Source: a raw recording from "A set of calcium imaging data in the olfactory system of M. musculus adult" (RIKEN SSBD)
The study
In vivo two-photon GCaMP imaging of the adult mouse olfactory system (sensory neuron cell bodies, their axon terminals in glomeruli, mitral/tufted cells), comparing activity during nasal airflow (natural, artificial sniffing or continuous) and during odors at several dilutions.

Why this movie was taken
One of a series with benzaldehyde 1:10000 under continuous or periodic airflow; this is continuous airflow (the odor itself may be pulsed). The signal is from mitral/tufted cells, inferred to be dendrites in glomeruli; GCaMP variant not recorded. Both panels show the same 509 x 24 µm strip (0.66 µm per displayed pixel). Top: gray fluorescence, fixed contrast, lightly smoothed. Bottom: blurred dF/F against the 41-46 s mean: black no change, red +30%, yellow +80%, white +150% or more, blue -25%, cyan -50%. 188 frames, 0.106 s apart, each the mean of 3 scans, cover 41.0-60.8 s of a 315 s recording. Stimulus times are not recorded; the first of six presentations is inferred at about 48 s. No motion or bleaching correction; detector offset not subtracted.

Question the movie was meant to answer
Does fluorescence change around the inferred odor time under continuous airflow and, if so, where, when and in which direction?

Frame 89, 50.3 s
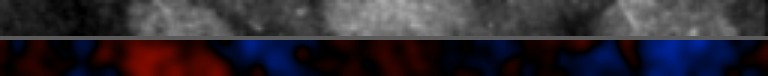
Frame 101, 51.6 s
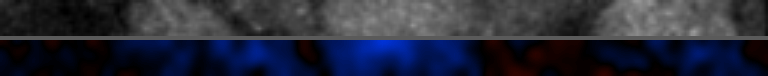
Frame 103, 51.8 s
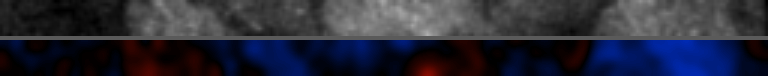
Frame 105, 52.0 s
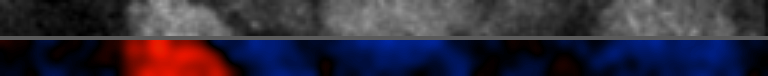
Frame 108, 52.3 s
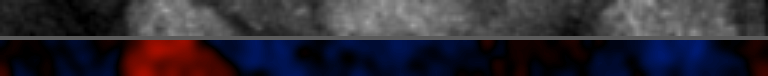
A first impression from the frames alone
Odor-responsive glomeruli stay below baseline for seconds after responding, then recover. Seen: after their large rises, both domains fall about 7% below the 41-46 s mean by 50.3-50.5 s. The dim one stays low into the last seconds. The third recovers intermittently and reaches its mean after about 59.7 s. The partial return argues against bleaching, and the unrecruited central glomerulus shows no matching sustained low. Established: periglomerular inhibition, reduced sensory release and after-hyperpolarisation can each lower ongoing tuft activity. Inference: the response removes tonic drive locally for up to about ten seconds, much longer than the one-second response. A focus change after the odor could contribute.

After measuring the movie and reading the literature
Two smell-activated glomeruli dip below baseline afterwards
After a roughly one-second response attributed to an odor, two of three responding spots in a mouse's olfactory bulb fall below their earlier brightness in both recordings; the dip is secure for about three seconds and may last longer.

The cause could not be tested: there is no calcium-independent colour, no odor-free recording, no terminal imaging, and only one of six presentations per file.

What is seen is narrower than the first reader's title. Three glomeruli light up at about 48.8 s, presumably to benzaldehyde. Two of the three then fall below their earlier brightness, in 2 of 2 movies of the same field. In the continuous-air movie the dim one averages 14% low and the third 11% low over 50.5-53.5 s; in the periodic-air movie the figures are 18 and 14%. The reader's 7% came from the colour panel, whose scale is about half. Of two non-responders, one stays within 2.5% in both movies, and the central one has only a brief low inside its usual wander. The third responder, G1, has the largest response area and no early low.

The duration is less certain than it looks. The dim glomerulus was already slipping by 0.6% per second before the odor in both movies. If that slope continued, its low would be gone after about five seconds, though the first three seconds would remain. Straight-line extrapolation is crude: it invents a 19% low in the quiet central glomerulus. The third was not falling beforehand, so its longer low stands. Recovery is partial. The dim one never regains baseline in either clip, and the third does so only in the main movie.

The periodic movie adds a second measure. The dim glomerulus pulses very regularly with each artificial sniff; after the odor all 17 cycles are smaller than the smallest of 13 before it, averaging 0.81. The third falls to 0.86 with overlap. G1 may fall as well (0.77, p = 0.09), so it is spared in level but perhaps not in swing. Once divided by the falling mean, the swing loss shrinks to 0.92 in the dim glomerulus and vanishes statistically in the third. Dimming by acid or blood could thus produce much of it.

Could processing have made this? Averaging three scans, blurring and gamma cannot create a local low, and swing results survive other scalings. The baseline window does set the apparent duration, the offset sets the percentage, and the excerpt hides later presentations. In-plane motion is at most 0.3 um on average; focus is unmeasured.

I put a neural cause at about 65%. Adaptation, inhibition and after-hyperpolarisation remain untested. Seconds-long suppression of responding mitral/tufted glomeruli after odor is already described (PMC13066794). What is left is a weaker clean-air sniff response, secure in one glomerulus of one movie.

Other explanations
1. Sensory-neuron adaptation as the sole cause (a version of the main reading, perhaps 25 of its 65 points). For: lower mean and sniff swing; suppressed M/T calcium usually accompanies lower glutamate (PMC8059884). Against: G1 has no early low, unless adaptation is receptor-specific. Untested.
2. Activity-driven acidification dimming GCaMP (12%). For: mean and swing fall nearly together. Against: G1, with an equal peak and the largest response area in both movies, does not dim early.
3. Slow drift of the dim glomerulus (10% for its late low; does not explain the abrupt first 3 s or the third). For: -0.6% per s before odor in both movies. Against: its trace turns upward after the odor.
4. Local blood-volume absorption (7%). Against: largest in the first 1-2 s, G1 spared. No reference; one search gave no specific time course.
5. Focus change or motion (5%). Against: neighbours steady, shifts small, same places in both movies. Axial shift not measurable.
6. Bleaching (1%). Against: abrupt onset, partial recovery, flat neighbours. The late plateau of the dim glomerulus in the other movie makes recovery a weaker argument there.

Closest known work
Nearest: PMC13066794 (opened). Two-photon GCaMP6f of M/T dendrites in glomeruli of awake mice, 5-s odors; OFF responses anticorrelated with ON responses, partly through suppression of ON-responding glomeruli, lasting several seconds and longer with repeats. Same: seconds-long post-odor suppression of responders. Differs: population analysis, longer odors, no controlled airflow or sniff-swing measure in the passages read. Left as new: at most the reduced clean-air sniff swing, firm in one glomerulus in one movie. It cites Patterson et al. 2013 (odor afterimage), not opened.

PMC8059884 (opened): suppressed M/T calcium goes with reduced glutamate, mainly during odor.
PMC4585128 (opened): 30-s odor reduces later odor responses for minutes, attributed to peripheral adaptation.
PMC13116878 (opened): basal glomerular activity is partly airflow-driven; no post-odor undershoot in the passages read.
PMC6597857 (opened): inhalation-linked suppression in M/T cells, including to clean air.
PMC3610170 and PMC8127944, opened: no match in the passages read.

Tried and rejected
- In-plane motion: registered traces keep the low (first attempt, a check, failed on a library argument).
- 'All responders': rejected, 2 of 3.
- 'Up to ten seconds' as a firm duration: withdrawn for the dim glomerulus after the pre-odor trend test.
- 'G1 spared' as a general statement: narrowed to mean level.
- 'Only peaks are lost': troughs fall too.
- Pure dimming: not excluded. Relative swing in the dim glomerulus is p = 2e-5 but only 0.92; cycles are not independent, so these p values are optimistic.
- Display scaling: swing result unchanged with raw gray, or with offset +0.2 or -0.02.
- Recovery time constant: undetermined.
- Main-movie fluctuation size: detrended SD fell slightly after odor in dim (3.0 to 2.4-2.7) and third (4.7 to 4.0), not tested.

